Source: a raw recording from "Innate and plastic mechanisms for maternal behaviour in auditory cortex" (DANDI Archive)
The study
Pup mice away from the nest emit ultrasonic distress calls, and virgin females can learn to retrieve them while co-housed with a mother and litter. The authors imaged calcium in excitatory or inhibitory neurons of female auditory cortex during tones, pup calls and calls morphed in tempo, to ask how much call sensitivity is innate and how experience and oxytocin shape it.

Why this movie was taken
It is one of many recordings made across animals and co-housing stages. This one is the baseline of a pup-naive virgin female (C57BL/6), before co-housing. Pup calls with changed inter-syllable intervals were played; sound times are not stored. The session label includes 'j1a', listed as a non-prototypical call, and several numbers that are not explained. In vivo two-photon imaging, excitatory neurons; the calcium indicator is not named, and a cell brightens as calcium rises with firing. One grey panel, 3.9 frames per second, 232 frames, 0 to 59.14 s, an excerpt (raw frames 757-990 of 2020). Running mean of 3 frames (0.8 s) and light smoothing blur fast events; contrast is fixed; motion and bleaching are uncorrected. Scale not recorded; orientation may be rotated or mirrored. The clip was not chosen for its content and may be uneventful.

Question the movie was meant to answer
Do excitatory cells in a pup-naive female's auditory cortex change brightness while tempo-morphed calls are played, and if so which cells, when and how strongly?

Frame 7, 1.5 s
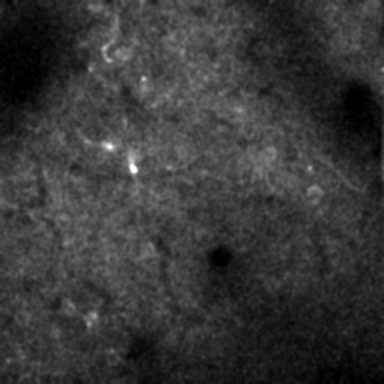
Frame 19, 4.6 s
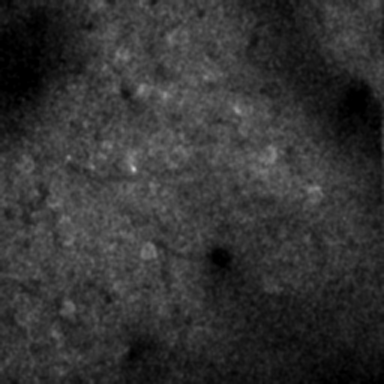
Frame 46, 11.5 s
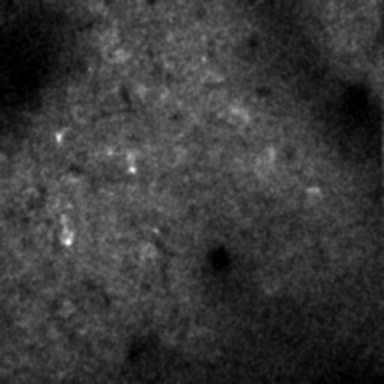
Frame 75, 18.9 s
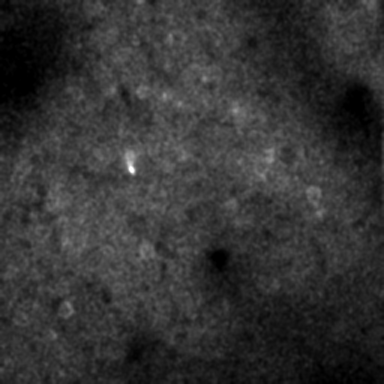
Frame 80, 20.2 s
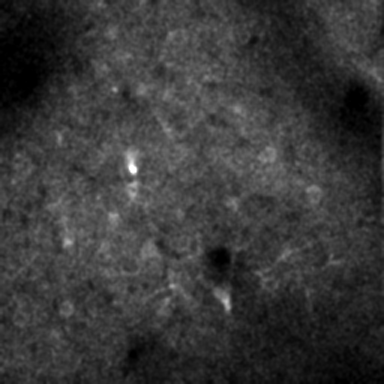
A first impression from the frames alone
The roughly 10 s recurrence may run through most of the clip, with changing membership, and not only at 21, 31.6 and 42 s. Seen: multi-structure activity appears near 1.5-2 s (compact structure, cell above it, hooked process, lower-left soma), 11.5-11.8 s (farther-left soma, spot toward the upper-left shadow, compact structure, small spots near the top), 21-21.8, 31.5-32, 42 and, less exactly, 53-54 s. The notes count only the middle three. The early and late groups share some members with the middle three, but not all. Inference: a fixed external period, such as repeated sound trials, would produce near-regular timing with variable recruitment. A slow arousal or network-excitability cycle could do the same. Sound times are missing, and activity also occurs between these times (27, 29, 34-37, 40, 50.9 s), so times picked by eye may overstate the rhythm.

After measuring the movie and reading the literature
A ten-second beat, perhaps the sound schedule
In one mouse that had never met pups, hearing-cortex cells brightened together about every 10 seconds in all six cycles of a one-minute clip, and two of five other recordings show a beat at nearly the same point of the frame count, which suggests but does not prove that it follows the call playback.

The first reader suspected that a roughly 10 s beat runs through the whole minute with different cells each time. What is missing comes first: sound times, silent trials and behaviour are not stored, so the cause cannot be tested directly, and the strength of the rhythm depends on how slow drift is removed. Without removal, a 30-50 frame period scan is not significant (p=0.155-0.275); with moving-average removal, treated alike in the surrogates, it is (p=0.007-0.040).

What is seen: 6 of 6 cycles rise, by 3 to 11% of the field mean, near 1.9, 11.8, 21.6, 31.7, 42.1 and 53.3 s. The best period is 40 frames, 10.24 s, under every detrending tried. No single cycle carries it, and the early and late ones alone show it. Tissue motion does not follow it. Yet 58% of cell onsets lie between beats.

The position in the original recording is the best available test of a schedule. Another naive mouse hearing morphed calls (rec_15981188) rises in 5 of 5 full cycles, with the same period and a phase of 4.0 frames modulo 40 against 3.8 here. A second naive session of this mouse sits at 4.9, but its rhythm is weak. Three of the five other recordings disagree, one of them a naive morphed-call recording from a third mouse, and the four naive morphed-call recordings together are not coherent (p=0.19). Two of five within 1.2 frames has a chance probability of 0.03, rising to 0.26 if the window is widened to 4 frames. A planted response of main's size would usually have been found in the disagreeing movies. They may use another start delay or stimulus list, which is untested.

Recording lengths of 20+40N frames and common practice favour a 10.24 s trial. I put evoked responses at about 72%.

Membership changes: 73 of 120 regions join at least one beat, mostly just one. Whether repeats exceed chance depends on threshold here, while in rec_15981188 a stable core returns at every threshold. Unlabelled call intervals could cause the turnover.

Processing: the three-frame mean broadens events but cannot make a 40-frame cycle; detrending can sharpen one, as above; the excerpt holds only about six cycles, which limits certainty; a single plane hides other cells.

The nearest opened paper, PMC11538960, already shows variable evoked calcium to repeated vocal sounds. Nothing biological is new; the possible use is recovering missing sound times.

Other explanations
1) Internal slow arousal or excitability cycle near 0.1 Hz, with phases agreeing by chance: about 0.14. For: phase disagreement in 3 of 5 other movies, non-coherence of the four naive morphed-call recordings (p=0.19), off-beat events (58% of onsets), slow rise at 25-43 s. Against: the same 40-frame period and nearly the same phase in rec_15981188, a different animal.
2) Chance spacing of irregular population events: about 0.11. For: without detrending, scan p is 0.155-0.275. Against: 6 of 6 cycles, leave-one-out stability, onset Rayleigh p=0.019.
3) Periodic acquisition or motion artefact: about 0.03. Against: different discrete cells and processes each time; motion uncorrelated with signal.
4) Movement or startle evoked by each sound: contained in the favoured account; not separable without behaviour.

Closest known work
NEAREST OPENED: PMC11538960 (passages read): two-photon L2/3 auditory cortex, vocal syllables presented 10 times each in random order every 5 s, single-trial and mean calcium traces. Same: evoked calcium to repeated vocal stimuli at a fixed interval. Differs: P12-P21 animals, male-call syllables, known sound times. Nothing biological is left as new here; only the inferred 40-frame schedule for these files, which I did not find in print.
PMC7677212 (source; tried, not open): same data; not checkable.
PMC9347310 (passages read): mouse L2/3 excitatory cells, each sound 10 times pseudorandomly; about 7-10% of cells responsive to a particular sound. Same: small responsive fraction. Differs: other sounds, 1.5 s interval.
PMC8387235 (passages read): auditory-cortex units and photometry to pup-call playback in co-housed virgins. Differs: no two-photon data in the passages read.
PMC13321355 (passages read): c-Fos pup-call mapping; no fast imaging in the passages read.
PMC6458908 (abstract opening only): infraslow prefrontal spiking, background for rival 1.

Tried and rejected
Claims narrowed after a check: scan p=0.001 and the "1 in 750" phase coherence (p=0.0013) are withdrawn as headline numbers, the first because detrending preceded shuffling, the second because the trio was chosen after looking. Pooling four naive morphed-call recordings (p=0.19) or all six (p=0.30) gave no common phase, so no dataset-wide clock is claimed. Onset Rayleigh test at 40 frames was significant only in main (p=0.019) and rec_15981188 (0.032). "Membership turns over at random" was rejected as threshold-dependent. A first planted control in rec_15980714 failed to raise the variance statistic. Planting main's mean response (peak 7%) was recovered within 3 frames in 20/20, 15/20 and 20/20 phases for rec_15980751, rec_15980990 and rec_15980714, but only 10-12 of 20 at half size: absence there speaks against a main-sized response at that phase, not a weaker one. Circular-shift excess of repeat cells also counts shared timing and was not used as reliability.

